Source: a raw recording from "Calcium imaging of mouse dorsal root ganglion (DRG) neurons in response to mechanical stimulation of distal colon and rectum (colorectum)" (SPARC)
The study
The authors image dorsal root ganglia (DRG), ex vivo and still connected to the mouse colorectum, to characterise how colorectal sensory neurons respond to mechanical stimuli (distension, mucosal shear) and then to chemicals (acidic hypertonic solution, inflammatory soup), and where those neurons lie.

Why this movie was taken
It is one of many recordings made across ganglia, mice and stimuli. It shows the T12 DRG of mouse 20200206 (female, 16.7 weeks, saline group). VGLUT2 sensory neurons express GCaMP6f (VGLUT2-Cre x Ai95D), brighter when calcium rises. The stimulus, read from the file name, is fluid flow along the colorectal lining (20-30 ml/min in the record); onset times are not recorded. Widefield; 175 frames, 0 to 34.8 s, about 0.2 s apart, one kept in 12, so brief events can be missed; the record's frame rate and pixel size do not fit this file. No scale. Top: fluorescence as deposited, reduced in size. Bottom: aligned field, each spot's rise over baseline relative to its surroundings (black none, white 4%), lightly smoothed; it hides field-wide changes, and movement, focus shifts or debris can light it up. Few neurons in a ganglion serve the colon, and the recording may be uneventful.

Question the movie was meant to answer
Do any neurons in this ganglion change calcium during mucosal shear and, if so, which ones and when?

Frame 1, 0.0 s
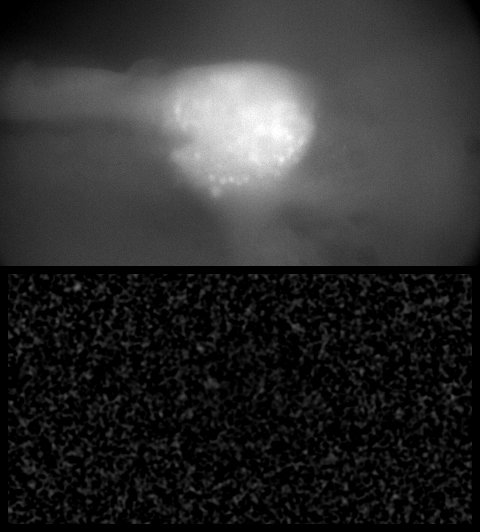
The T12 dorsal root ganglion holds the cell bodies of sensory neurons, each sending one axon branch to the periphery and another to the spinal cord. A small minority serve the colorectum, and at this thoracolumbar level they are known to travel mainly in the splanchnic nerves. When flow drags on the mucosa, mechanically gated channels in the endings can depolarise them. Spikes then run to the ganglion and can invade the soma, where voltage-gated calcium channels open and GCaMP6f brightens within a fraction of a second, then fades more slowly as calcium is cleared. The experiment asks whether shear recruits any of these neurons. The likely sign is one or a few isolated somata lighting up, since neighbours often serve skin or muscle.

For now the ganglion appears at rest. VGLUT2-lineage neurons crowd the bulb, their glow merging through its depth, with single round somata resolved mainly along its margin; a dimmer nerve or root joins one side and a fainter trunk leaves below. Bright cells here are not necessarily active, because steady brightness also reflects reporter level and overlapping cells. The rise-over-baseline map shows only fine speckle, with no soma standing out. Whether flow has begun is unknown.

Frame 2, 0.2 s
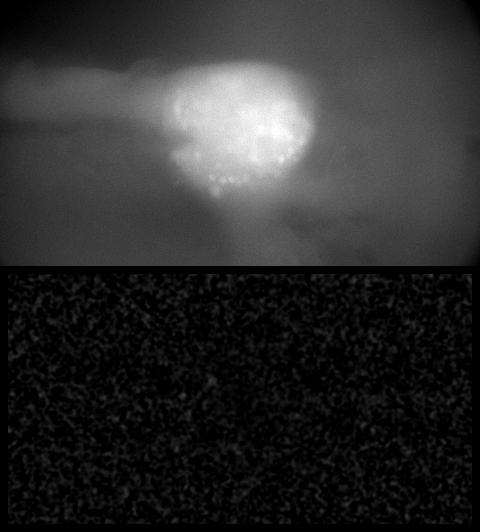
The ganglion still looks at rest: no VGLUT2 neuron shows a calcium rise over this fifth of a second. GCaMP6f could report a burst of spikes invading a soma in that time, so the lack of a rise argues against strong, synchronous recruitment just now. Sparse firing, or activity in deep cells hidden by the overlying glow, could still go unseen.

Two faint patches, one inside the ganglion and one near the margin where the nerve or root joins, lie in about the same places as before, whereas most of the surrounding speckle has rearranged. That persistence makes them worth following. They could be neurons with calcium slightly above baseline, perhaps from spontaneous firing or a response already under way, but neither clearly brightens, and a slight shift or focus change at bright tissue could look the same. Neither can yet be called a response to shear.

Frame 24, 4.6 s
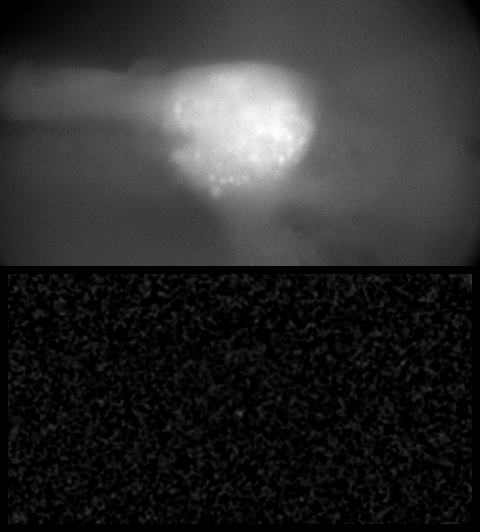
The ganglion stays largely quiet over these four seconds, with no VGLUT2 neuron showing a sustained calcium rise. The two faint patches followed earlier sink back into the speckle at different speeds: the one near the nerve is lost by 0.8 s, whereas the inner one lingers, at less than about 1% of the local brightness, until about 2.6 s. The tissue neither shifts nor changes focus measurably, so the inner patch was probably a neuron still clearing calcium from spikes fired before the recording began, its light blurred by overlying cells. Neither patch was the start of a growing response.

One new compact spot now stands out weakly within the lower half of the ganglion, above the row of marginal somata. It is about the size of a soma, was absent at 3.8 s and begins to rise at about 4.4 s, so it could be a single neuron beginning to fire, as sparse colonic innervation would predict. It is still brief and well below the 4% ceiling, so it is a candidate: a real transient should persist or grow, then decay in place.

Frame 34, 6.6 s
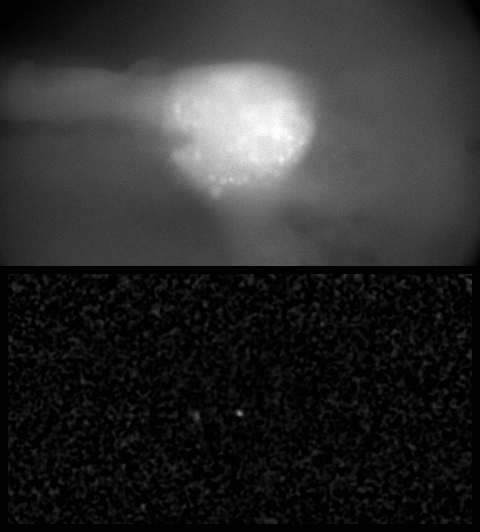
One neuron is now very probably active: the candidate soma in the lower half of the ganglion has stayed in place and brightened, passing the test set earlier. Its GCaMP6f signal climbs for about 1.5 s and then holds from about 5.8 s, at roughly 2% of the local brightness. In DRG somata imaged this way GCaMP6f usually returns to baseline within 1-2 s, and transients begin to add up above about one spike every two seconds [PMC6513768]. A climb that levels off therefore suggests repeated firing, with calcium entry coming into balance with clearance. Glow from overlying cells probably dilutes the true rise. Movement is unlikely, since the tissue does not shift measurably and the equally sharp marginal somata have not lit up with it.

A second, weaker patch emerges on the lip of the notch farther from the nerve or root, visible from about 5.2 s and clearer at 6.6 s. With the tissue still, it is probably another neuron joining later. Staggered, sparse activation would fit shear-sensitive afferents, but without a flow onset, spontaneous firing remains possible.

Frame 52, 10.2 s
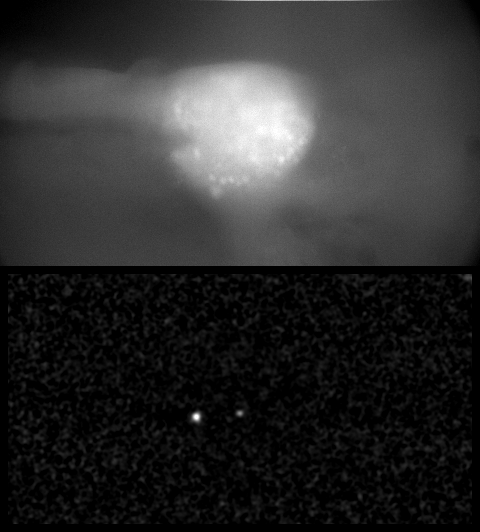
A second neuron, on the far lip of the notch, now very probably fires in bursts, while the first holds a level plateau. The lip neuron's GCaMP6f signal sinks by 7.2 s, returns to a modest peak at about 8.2 s, falls to less than a third of that by 9.2 s, then climbs from 9.6 s to the 4% ceiling at 10.2 s. Fast rises followed by losses with a time constant of about 0.6 s fit brief spike bursts separated by calcium clearance, at a speed expected of GCaMP6f in these somata [PMC6513768]. The last, larger rise probably reflects more spikes close together. The patch is now round and soma-sized, the raw fluorescence rises and falls with it, and the tissue stays still, so flicker at the bright edge does not explain it.

The first neuron's signal is unchanged since 6.6 s. Calcium left from one burst would have begun to clear, so it is probably still firing at a steady, low rate. Two cells with different timing argue against one synchronous volley. Both could be shear-sensitive colonic afferents, but spontaneous firing is not excluded.

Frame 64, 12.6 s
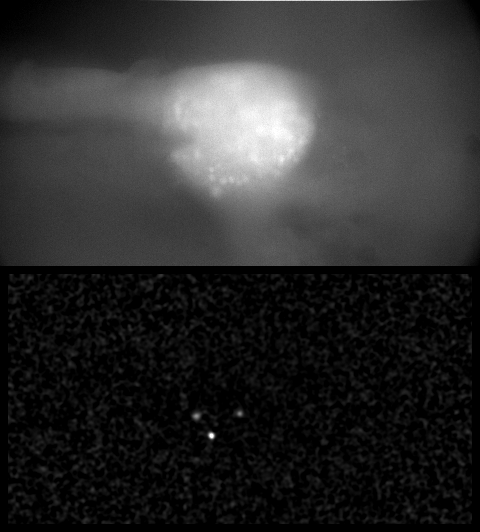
A third neuron has now been recruited, while the lip neuron's calcium is falling and the first neuron's is almost steady. The new soma lies just inside the marginal row at the ganglion's lower edge. It is barely detectable at 10.6 s, faint at 11.0 s, and climbs to the 4% ceiling by 12.6 s, when it is also visible in the raw fluorescence. This climb over about two seconds suggests a train of spikes adding calcium faster than the soma clears it. Its neighbours in the row stay dark, which argues against movement.

The lip neuron declines in steps over 2.4 s, pausing near 11 s and again near 12.4 s. Left to clearance alone, its calcium fell much faster after the 8.2 s burst, so the slower, broken decline suggests that sparser spikes are still topping it up.

Three scattered cells starting seconds apart could reflect different mechanical thresholds or endings reached at different times, but without a flow onset spontaneous firing remains possible.

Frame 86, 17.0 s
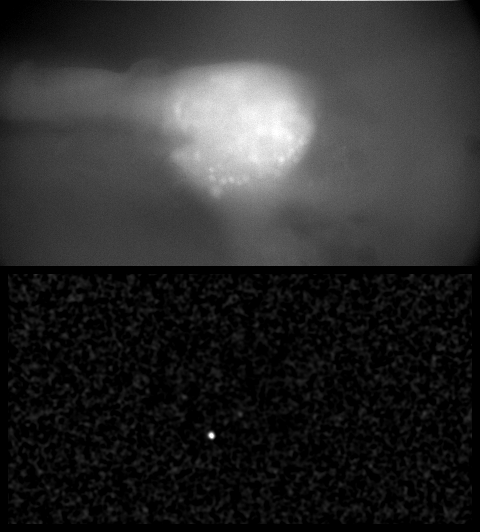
The three cells now diverge: the neuron just inside the lower marginal row keeps its calcium high, the first neuron is slowly declining, and the lip neuron has gone quiet. The marginal cell stays at or above the 4% ceiling throughout these 4.4 s, and its raw fluorescence also holds level, about 5% above rest, so no decay is hidden above the ceiling. It is therefore probably still firing, with spike-driven calcium entry keeping pace with clearance. A slowly adapting afferent could do this under steady flow, although colonic mucosal afferents are known to answer light stroking with only a brief burst [PMC6288476].

The first neuron has dimmed to about half of its plateau by 17.0 s. That is far slower than GCaMP6f usually decays in these cells, so its firing is probably thinning out rather than stopped.

The lip neuron's signal drains between 12.4 and 14 s with a time constant of about 0.6 s, the same as after its 8.2 s burst, as expected if firing simply stopped. A tiny flicker on the other, nerve-side edge of the notch at 15.2-15.8 s is too weak to count as recruitment.

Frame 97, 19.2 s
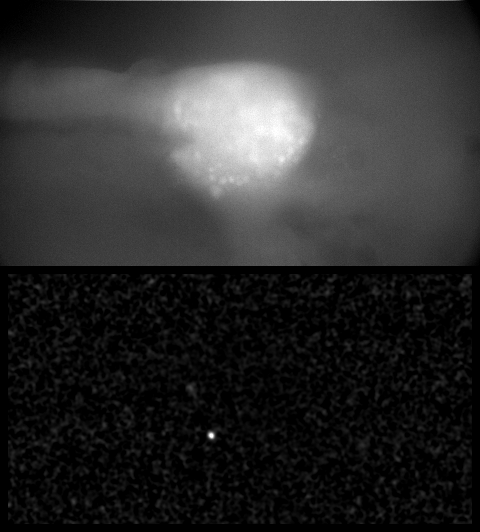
The neuron just inside the lower marginal row is very probably still firing. Its GCaMP6f signal has stayed at the ceiling for more than six seconds since 12.6 s, and beneath that ceiling the raw fluorescence steps up from about 5% to nearly 7% above rest around 18.4 s before easing back. A fresh rise needs fresh calcium entry, so this is renewed or faster spiking rather than one large load slowly clearing. If flow is on, this would suit a slowly adapting afferent.

The first neuron keeps fading, to about a quarter to a third of its plateau by 19.2 s and close to the speckle, consistent with firing that has become sparse.

A soma on the nerve side of the notch begins to brighten at about 18.6 s and is still weak at 19.2 s. It lies a few soma widths from the lip neuron, across the notch, so it is a different cell. It is diffuse at this level, perhaps because overlying cells blur it, but the tissue has not shifted or changed focus, so it is probably the start of calcium entry in a fourth neuron. It needs to sharpen or grow to be sure.

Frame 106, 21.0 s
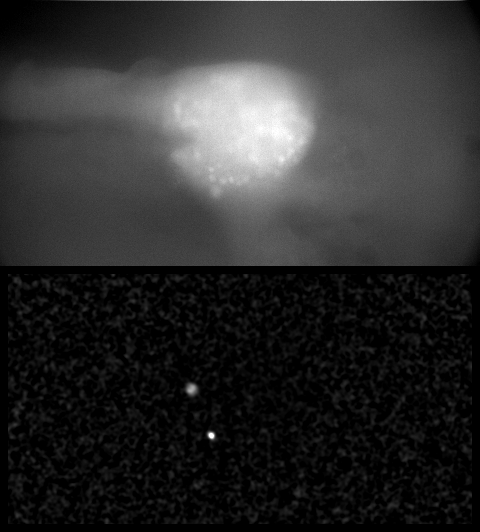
A fourth neuron, on the nerve side of the notch, is now very probably firing repeatedly: the diffuse patch that was in doubt at 19.2 s has climbed almost without pause for 1.8 s and filled out into a round, soma-sized signal, still below the 4% ceiling. This gradual rise fits a spike train whose calcium adds up faster than the soma clears it. A tissue shift would more likely light a strip along the edge and disturb the neighbouring somata, which stay dark. The signal is about twice as wide as the marginal cell's and softer, suggesting a larger soma or a deeper one blurred by overlying tissue. It is not the lip neuron resuming, because that cell lies on the opposite side of the notch and remains quiet.

The lower marginal neuron remains at the ceiling after more than eight seconds, further favouring sustained firing. The two cells' different time courses suggest independent inputs, though whether shear drives either remains open.

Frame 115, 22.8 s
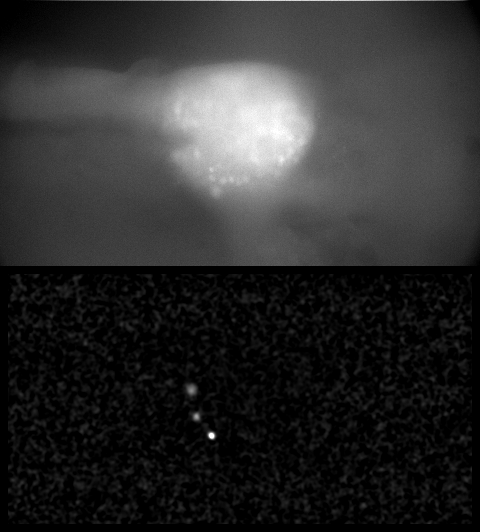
The lip neuron has started firing again, between the nerve-side notch neuron and the lower marginal neuron. It is dark at 21.6 s, barely visible at 22.0 s and climbs steadily to a compact, soma-sized signal at 22.8 s, in the same place as its activity around 10 s. A rise over about a second, still below the 4% ceiling, suggests repeated spikes whose calcium is summing. After some eight quiet seconds, this makes it an intermittently firing cell.

The nerve-side neuron has passed its peak, reached around 21.4 s, and dims gradually in place. That suits firing that has slowed or stopped while calcium is cleared.

The marginal neuron stays at the ceiling and its saturated area widens. Its raw fluorescence climbs from about 5.5% to about 7% above rest around 22.0-22.4 s, so it has probably sped up its firing. With one cell climbing, one falling and one held high, a shared movement or a single synchronous volley is unlikely. Their link to shear remains unproven.

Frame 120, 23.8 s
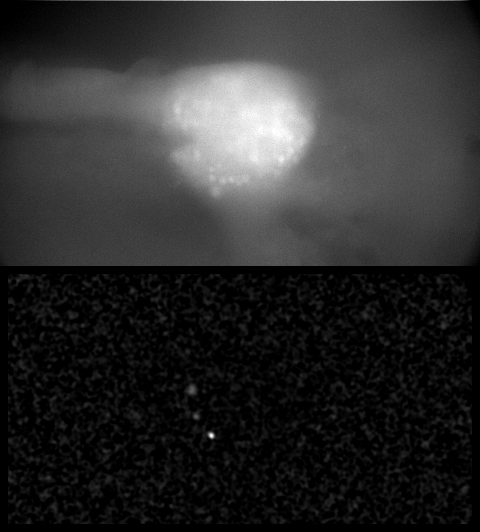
The lip and marginal neurons are now losing calcium, which suggests that firing has slowed or stopped in both while pumps and exchangers clear the soma. The lip neuron holds its brightness until about 23.2 s, then falls to about half by 23.8 s. Its roughly two-second rise and fall fits a short spike train better than sustained firing. The nerve-side neuron dims only until about 23.4 s and is edging up again by 23.8 s, perhaps because a few new spikes have begun to outpace clearance.

The lower marginal neuron still reaches the 4% ceiling at its centre, but the saturated area shrinks and its raw fluorescence drops from about 7% to below 4% above rest. This is its first clear decline after some eleven seconds, as adaptation or slowing input would produce.

The ganglion neither shifts nor changes focus measurably, so the overlapping declines are calcium signals rather than an imaging effect. They do not share one time course, and without flow timing they cannot be tied to shear ending.

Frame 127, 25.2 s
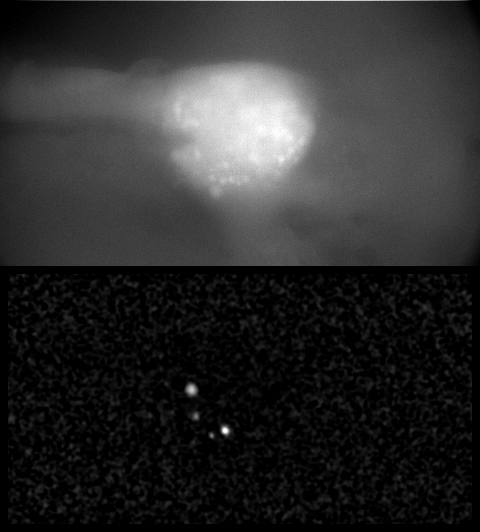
A fifth soma fires abruptly close to the lower marginal neuron, just as that neuron's calcium finally falls. In the raw fluorescence the new cell is at rest at 25.0 s and more than 7% above rest at 25.2 s, when it also reaches the 4% ceiling. A rise completed within 0.2 s suggests a tight burst, or even one or two spikes, since a single spike can raise GCaMP6f by more than 3% in such somata [PMC6513768]. This is unlike the slow climbs of the earlier cells. It lies clearly apart from the first neuron, so it is a newly active cell.

The marginal neuron holds the ceiling until about 24.4 s, then loses most of its signal within a second. Calcium cleared that quickly confirms that the long plateau needed sustained firing, which has now slowed or stopped.

The nerve-side neuron climbs steadily again from about 24.0 s, and the lip neuron partly recovers. The declines at 23.8 s were therefore not a common end to activity. These opposing changes, in fixed places, argue against a shared focus shift or movement; a link to shear remains unproven.

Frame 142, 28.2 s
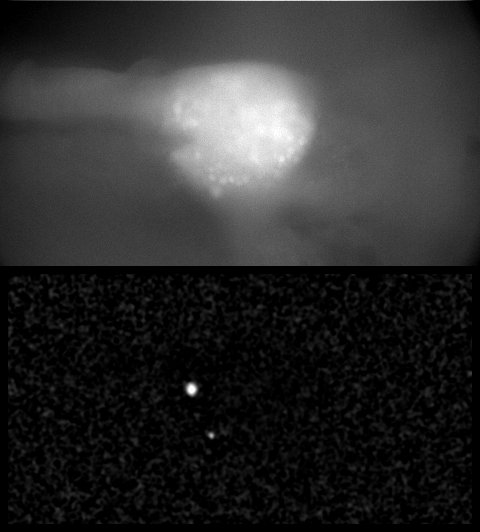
The nerve-side notch neuron is now the ganglion's most active cell, probably firing at its highest rate so far. Its GCaMP6f signal continues the climb that began near 24 s, reaches the 4% ceiling by about 26.2 s and holds there to 28.2 s. Its raw fluorescence levels off just below 7% above rest, so calcium entry with each spike about matches clearance. This second, larger rise in the same place suggests renewed firing.

The abruptly recruited soma behaves differently: it stays at the ceiling until 25.6 s, falls sharply by 26.2 s and is lost by 27.6 s, with a time constant of about 0.8 s. Its fast rise and two-second decline fit one short burst followed by calcium clearance.

The lower marginal neuron nearly disappears at 26.2 s, then jumps by 26.8 s to over a third of its former plateau and rises again at 28.2 s, so it has resumed firing in short bursts. The lip neuron also peaks briefly near 27 s, then fades by 28.2 s while the marginal cell rises. Activity continues to pass between largely independent cells; none can yet be tied to shear.

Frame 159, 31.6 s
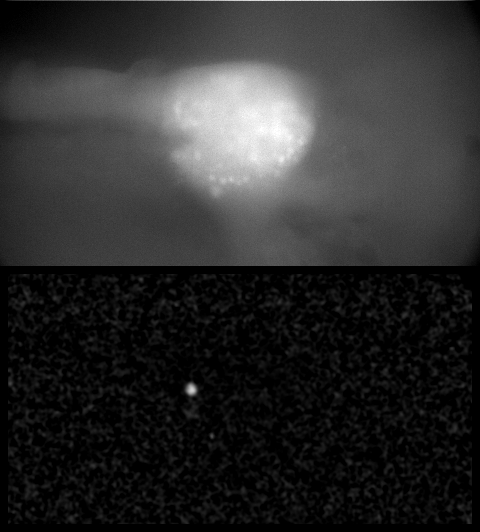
The nerve-side notch neuron is probably slowing its firing, so its calcium is drifting down after several seconds of high activity. Its GCaMP6f signal is at the 4% ceiling until about 29.2 s, then eases below it, and it is clearly dimmer though still the brightest cell at 31.6 s. A decline this gradual, with calcium elsewhere in the ganglion clearing in about a second, suggests continuing but sparser spikes partly offsetting clearance.

The lip neuron has another brief episode: it reappears at 29.6 s, peaks at about 30.6 s and has largely faded by 31.6 s. Recurrence in the same place confirms an intermittently firing neuron. A weak, diffuse patch remains just outside it at 31.6 s, perhaps a deeper neighbour.

The lower marginal neuron fires two short bursts, peaking at 29.0 and 30.4 s, and is weak by 31.6 s. The second nearly coincides with the lip neuron's episode, but the first occurs while the lip neuron is silent, and their fluctuations show no correlation over the recording so far. The shared peak is therefore probably chance rather than common input. Without flow timing, the waning activity cannot be tied to shear ending.

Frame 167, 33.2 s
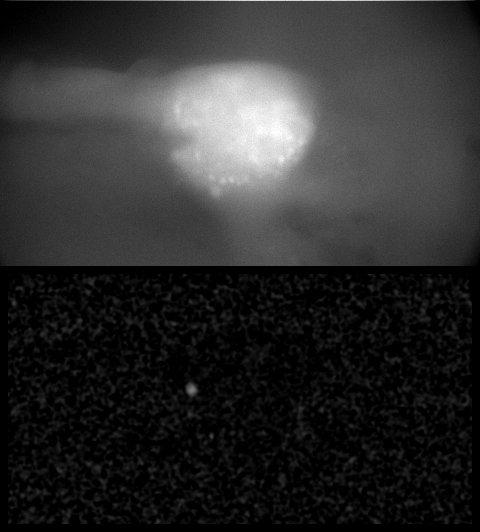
The lower marginal neuron probably fires another short burst, while the nerve-side notch neuron's calcium keeps draining. The marginal cell's GCaMP6f signal is faint at 31.8 s, jumps by 32.2 s to a compact peak below the 4% ceiling, then fades from 32.6 s to a weak spot at 33.2 s. That quick rise and roughly one-second decay suit a few closely spaced spikes followed by clearance. After its earlier plateau, this neuron now fires intermittently, as weaker drive or reduced excitability could produce.

The nerve-side neuron dims without a strong upstroke but pauses in its decline around 32.4-32.8 s, so its firing has probably become sparse rather than stopped. The lip neuron shows only a faint trace at 33.0 s, too weak to count as another episode.

Because the marginal burst occurs without its partners, common input is an unconvincing general explanation. Whether shear drives this activity remains open.

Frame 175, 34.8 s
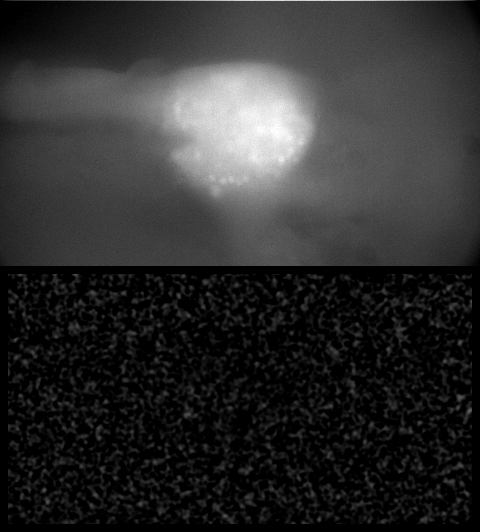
The ganglion is approaching its resting state as the nerve-side notch neuron loses calcium. Its GCaMP6f signal fades almost continuously from 33.2 s to a faint trace at 34.6 s. It has not quite reached rest, because its raw fluorescence is still about 1% above its starting level at the end, roughly a fifth of its peak. Its fall since about 30 s has a time constant near 3 s, slower than its own decline after 21.4 s, so a few sparse spikes probably continued. Its fainter look at 34.8 s coincides with coarser speckle across the whole map and is mostly noise. The lower marginal neuron's weak spot disappears after about 33.8 s. The trace across the notch at 34.0-34.2 s lies just outside the lip neuron, where a weak patch has lingered since about 31 s. It may be a deeper, weakly active soma, but it is too faint to count.

Over the recording, five scattered somata changed calcium, at different times: some held high for seconds, others flared briefly. Such sparse, staggered activity would suit colonic afferents sensing shear, but without a flow onset or a no-flow comparison, spontaneous firing fits too.

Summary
VGLUT2 sensory neurons send spikes from their peripheral endings past the ganglion. When spikes invade a soma, calcium enters and GCaMP6f brightens, then dims as calcium is cleared. The ganglion begins quiet, apart from a faint inner patch that fades by about 2.6 s. Five separate somata then become active in a staggered sequence.

The first, in the lower half, rises from 4.4 s, holds to about 12 s and fades slowly until about 20 s. The lip neuron, on the notch lip farther from the nerve, fires repeatedly, peaking near 8.2, 10.2, 23, 24.4, 27 and 30.6 s. The marginal neuron rises from about 10.6 s, holds at or near the ceiling until about 24.4 s, then fires in short bursts until 33 s. The broader nerve-side notch neuron climbs from 18.6 s to 21.4 s, dips at 23.4 s, is strongest from 26 to 29 s and is almost at rest by the end. The fifth jumps within 0.2 s at 25.2 s and is gone by 27.6 s. The tissue does not shift or change focus measurably, so these are calcium changes.

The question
Partly answered. Five neurons change calcium, all in the lower half or beside the notch, while most of the ganglion shows no local rise. The frame at 10.2 s shows the first and lip neurons; 21.0 s the marginal and nerve-side neurons; 25.2 s four cells together, including the abrupt one. The quiet frame is 0.0 s.

This movie alone cannot show that shear caused the activity, because flow onset and a no-flow control are missing. Other recordings of this ganglion help. The nerve-side and marginal neurons are active in both shear recordings examined and silent in both recordings labelled as probable distension, which suits mucosal afferents. The lip neuron is active in all four, so its firing is not specific to shear and may be ongoing. With two recordings of each kind, this is suggestive only. Mucosal afferents are also known to be rare in the splanchnic supply, about 4% of its mechanosensitive fibres, and muscular-mucosal ones have not been found there [PMC6288476]. Colonic projection is unproven.

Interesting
1. The lip neuron fires in recurring episodes. In one distension recording it is already active near the start and stops partway through. Intrinsic firing, colonic contractions or another target organ could drive it. I am sure of the recurrence, unsure of the cause. Recording without stimulus, then with contractions blocked, would help separate these.

2. The marginal neuron's plateau of about 12 s contrasts with the fifth cell's flare. GCaMP6f usually returns to baseline within 1-2 s in such somata [PMC6513768], and the marginal signal itself falls within about a second once it drops, so the plateau needs sustained firing. Slowly and rapidly adapting afferents are a guess, since mucosal afferents usually give brief bursts [PMC6288476]. Timed flow steps with single-fibre recording would test it.

3. The nerve-side neuron's signal is about twice as wide as the marginal cell's, and the active cells here occupy one sector. This could mean a larger soma type and local grouping, or depth blur and better visibility there. My confidence is low, as the distension recordings also show active cells elsewhere in the ganglion. Colonic retrograde tracing with confocal or two-photon imaging would show soma size and position.

